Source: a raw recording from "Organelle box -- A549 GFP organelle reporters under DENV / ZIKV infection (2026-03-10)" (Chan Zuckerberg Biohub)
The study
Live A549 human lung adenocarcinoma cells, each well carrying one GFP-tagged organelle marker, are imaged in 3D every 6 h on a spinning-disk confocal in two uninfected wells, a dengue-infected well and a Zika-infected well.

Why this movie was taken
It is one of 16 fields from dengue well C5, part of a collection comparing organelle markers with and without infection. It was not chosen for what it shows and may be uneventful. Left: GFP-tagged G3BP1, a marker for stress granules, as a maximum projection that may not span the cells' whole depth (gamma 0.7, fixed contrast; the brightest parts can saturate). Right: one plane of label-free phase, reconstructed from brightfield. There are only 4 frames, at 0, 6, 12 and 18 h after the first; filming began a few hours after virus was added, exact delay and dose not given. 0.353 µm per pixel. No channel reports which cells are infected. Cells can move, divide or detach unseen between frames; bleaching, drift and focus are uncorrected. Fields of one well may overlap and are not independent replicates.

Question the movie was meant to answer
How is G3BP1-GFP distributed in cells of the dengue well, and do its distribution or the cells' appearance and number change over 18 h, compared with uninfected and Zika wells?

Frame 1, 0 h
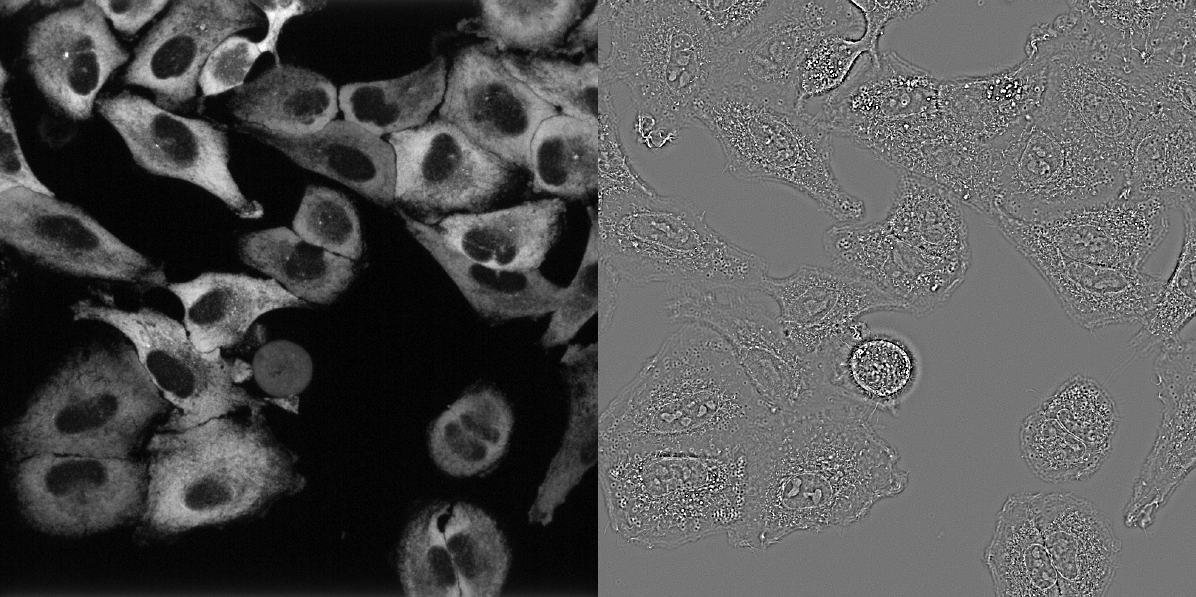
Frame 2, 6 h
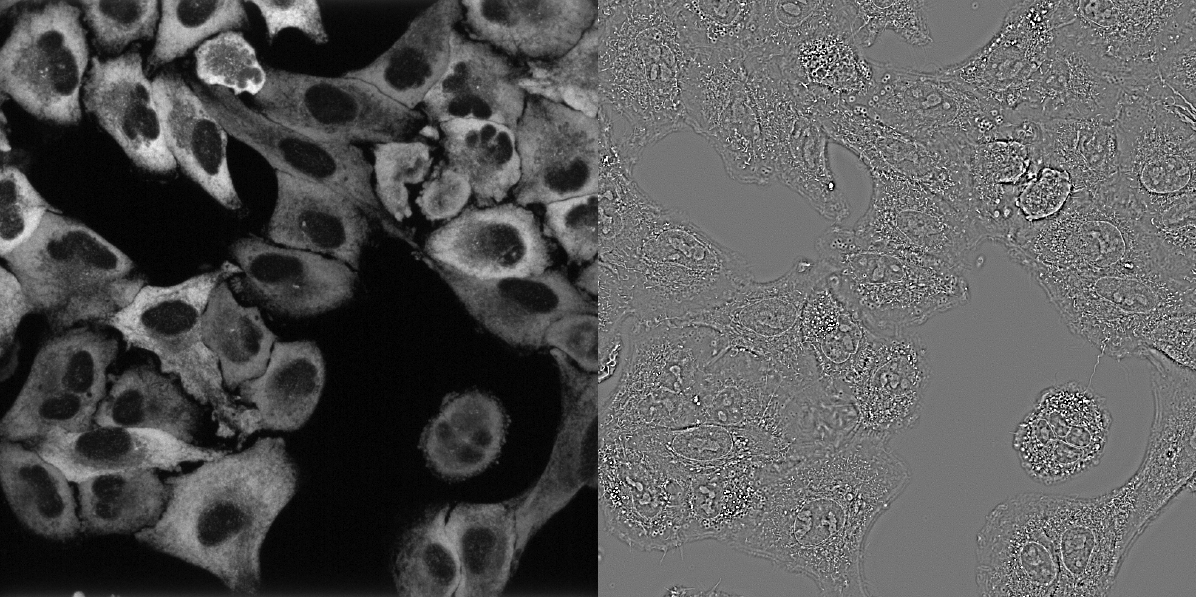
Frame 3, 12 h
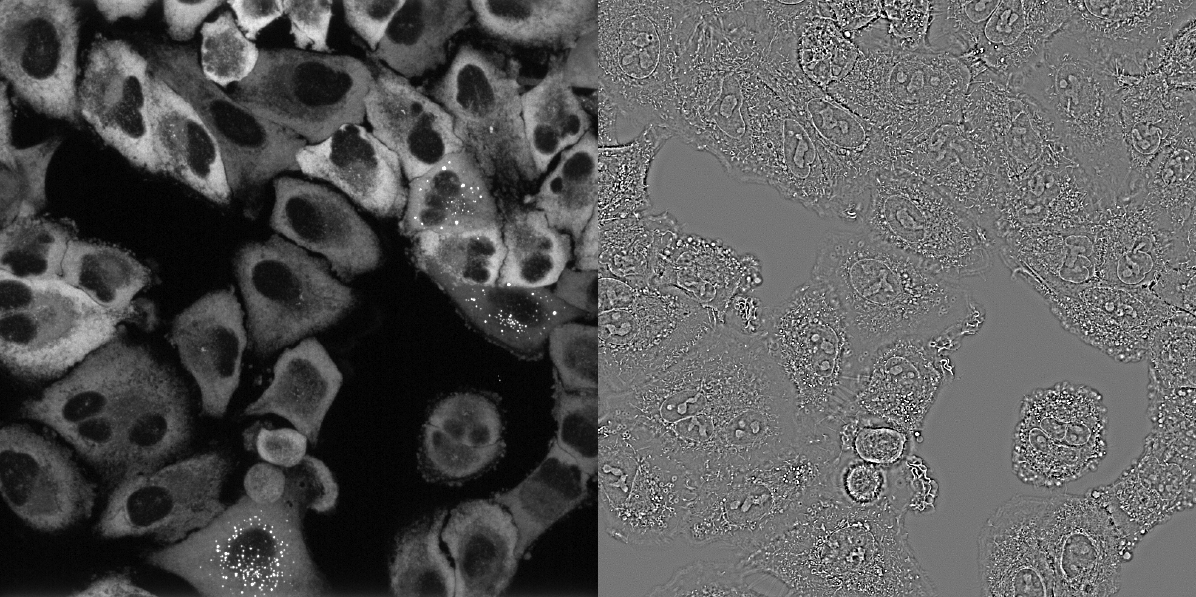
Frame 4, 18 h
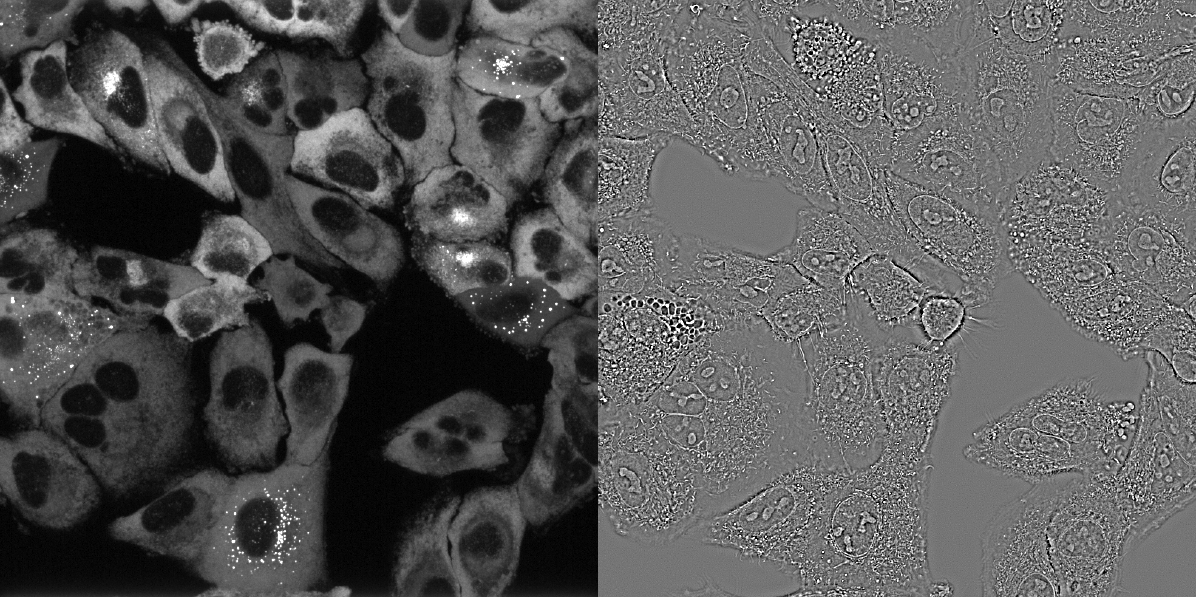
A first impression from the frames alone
Small round G3BP1 granules appear late and in single cells, and may be RNase L bodies instead of stress granules. Seen: granules are absent as a response at 0 and 6 h, present in three cells at 12 h, and present again in at least two of the same positions and in new cells at 18 h. Most are round and about 0.7 µm wide, and the cells stay spread. Known: PKR-driven stress granules and RNase L-dependent bodies both contain G3BP1, and A549 cells can make the latter. Inference: the small round shape and presence at two consecutive time points fit RNase L bodies at least as well. If so, counting G3BP1 puncta as translational stress in this collection would be misleading.

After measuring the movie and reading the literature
Late G3BP1 dots in dengue and Zika wells
In 3 of 3 fields from a dengue and a Zika well, but 0 of 2 uninfected fields, some lung cells fill with tiny bright G3BP1 dots from about 6 to 12 hours into filming; published work on this cell line makes RNase L bodies the likelier identity, but nothing in these movies tests that against classical stress granules.

What cannot be said first: no test of granule identity is possible here. There is no eIF3, PABP, mRNA, p-eIF2α, drug or knockout, and no marker of infection. "RNase L bodies" is a literature-based preference.

What is seen: G3BP1-GFP starts diffuse in the cytoplasm. At 12 h, 3 spread cells carry dozens of bright dots; 2 of the 3 still do at 18 h, when others join. Compact-spot counts are 4, 4, 126 and 166. The same measurement finds the rise in 3 of 3 other infected fields (to 55 and 138 in dengue, 167 in Zika) and in 0 of 2 uninfected fields (13 and 8 at 18 h, a slight rise of their own). All fields share contrast and projection, so projection or saturation cannot explain the difference, though both distort size, shape and crowding. With one well per virus, a well effect is not formally excluded.

The dots measure about 0.5-0.6 µm, 1.3-2 pixels, and many are saturated. The reader's "round" is therefore not usable evidence. The reader also missed a second pattern at 18 h, dense juxtanuclear clouds. Persistence over two frames does not separate the candidates either. 

Which candidate? Dengue 2-infected wild-type A549 form RNase L bodies, knockouts form stress granules, and about half of infected cells do not activate the pathway. Wild-type A549 are reported to make only RNase L bodies in response to dsRNA. On the other side, dengue 4 and Zika cause PKR-dependent eIF2α phosphorylation late in A549 infection, and the reporter line's RNase L status is unknown.

RNase L activation is reported to raise nuclear G3BP1. Here the nuclear/cytoplasmic median was about 0.26 in 11 granule measurements and 0.14 in 25 granule-free ones, but 8 of the 11 fall inside the granule-free range, two off-target regions were removed afterwards, placement was by hand and unblinded, and projection contaminates nuclei. Cytoplasmic texture and brightness did not differ (p=0.42, 0.73). I treat this as weak.

I put RNase L bodies at 0.65, stress granules at 0.25. The warning that G3BP1 dots should not be read as translational stress by default is sound, but published reviews already make it for A549. The nearest opened paper is PMC9651596; what is left is a live view of onset over 18 h. A cloud-to-dots sequence rests on 1 likely cell, with 2 of 2 main-movie cells showing no prior cloud. Faster imaging with PABPC1 and an RNase L knockout would settle both.

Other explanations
1. PKR-driven stress granules, about 0.25. For: DENV4 and ZIKV induce PKR-dependent p-eIF2α in A549 after 12 h, peaking at 24 h (PMC10653888), compatible with late onset; about half of DENV-infected A549 do not activate RNase L decay. Against: published RNase L dominance in wild-type A549. Untested here. Persistence at two time points fits either.
2. Mixture: clouds and scattered dots are different bodies or stages. This overlaps with the other readings, about 0.3. For: two visible patterns. Untested.
3. Reporter aggregation, plate ageing or phototoxicity: about 0.05. Against: 0 of 2 uninfected fields show granule-filled cells. They do show isolated bright dots and a slight late rise. A well effect other than virus cannot be excluded with one well per virus.
4. Dying or mitotic cells: <0.05. Right-hand granule cells stay spread; rounded cells in DENV_8 have smooth GFP.
5. Projection, saturation, hot pixels, splicing: <0.02 for the presence of dots (same processing in all wells; confined to cells). They can distort size, shape and cloud density.

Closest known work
Nearest, opened: PMC9651596 (passages and captions, not figures). DENV2-infected A549, 48 h, MOI 1: wild-type form RLBs, RNase L-KO form SGs; about half of infected cells do not activate RNase L decay; nuclear G3BP1 rises after poly(I:C). Captions of Fig 1 and Fig 9 suggest they show this. Same: cell line, virus (serotype here unknown), cell-to-cell heterogeneity. Differs: fixed endpoint and antibody stain with knockouts; here live GFP, four time points, plus a Zika field. Left as new: only the live 0-18 h view of onset, without molecular identity.
PMC7008361 (opened in part): defines RLBs as smaller, more spherical, PKR- and p-eIF2α-independent; live imaging after poly(I:C).
PMC10830107 (opened in part): wild-type A549 make only RLBs to dsRNA; assays rRNA cleavage 24 h after WNV, ZIKV or DENV2.
PMC11234502 (opened in part): review; RLBs seen with several flaviviruses; argues that foci called SGs in A549 and U-2 OS in one poly(I:C) study were likely RLBs, close to the first reader's caution.
PMC8177694 (opened in part): most DENV2-infected A549 lose GAPDH mRNA via RNase L.
PMC10653888 (opened in part): PKR-dependent p-eIF2α in DENV4/ZIKV A549; supports the SG rival.
PMC13336449 (not opened; opening only): sfRNA condensates. PMC6613768 (not opened; abstract opening only): ZIKV disrupts arsenite SGs.

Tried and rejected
A difference-from-median detector gave 97-486 spots everywhere, controls included; not used. A looser peak detector also gave 14-57 spots in controls, and in Zika was not monotonic (58, 143, 134, 334); used only for grouping. Smoother cytoplasm in granule cells: not found (CV 0.146 vs 0.173, p=0.42). Dimmer cytoplasm: not found (p=0.73). Fixed-box single-cell tracking missed cells and was dropped; first nuclear/cytoplasmic attempt had misplaced ROIs; the second still had two, excluded by hand from the quoted medians without recomputing p. No tool calls remained to redo it, or to count cells by segmentation.

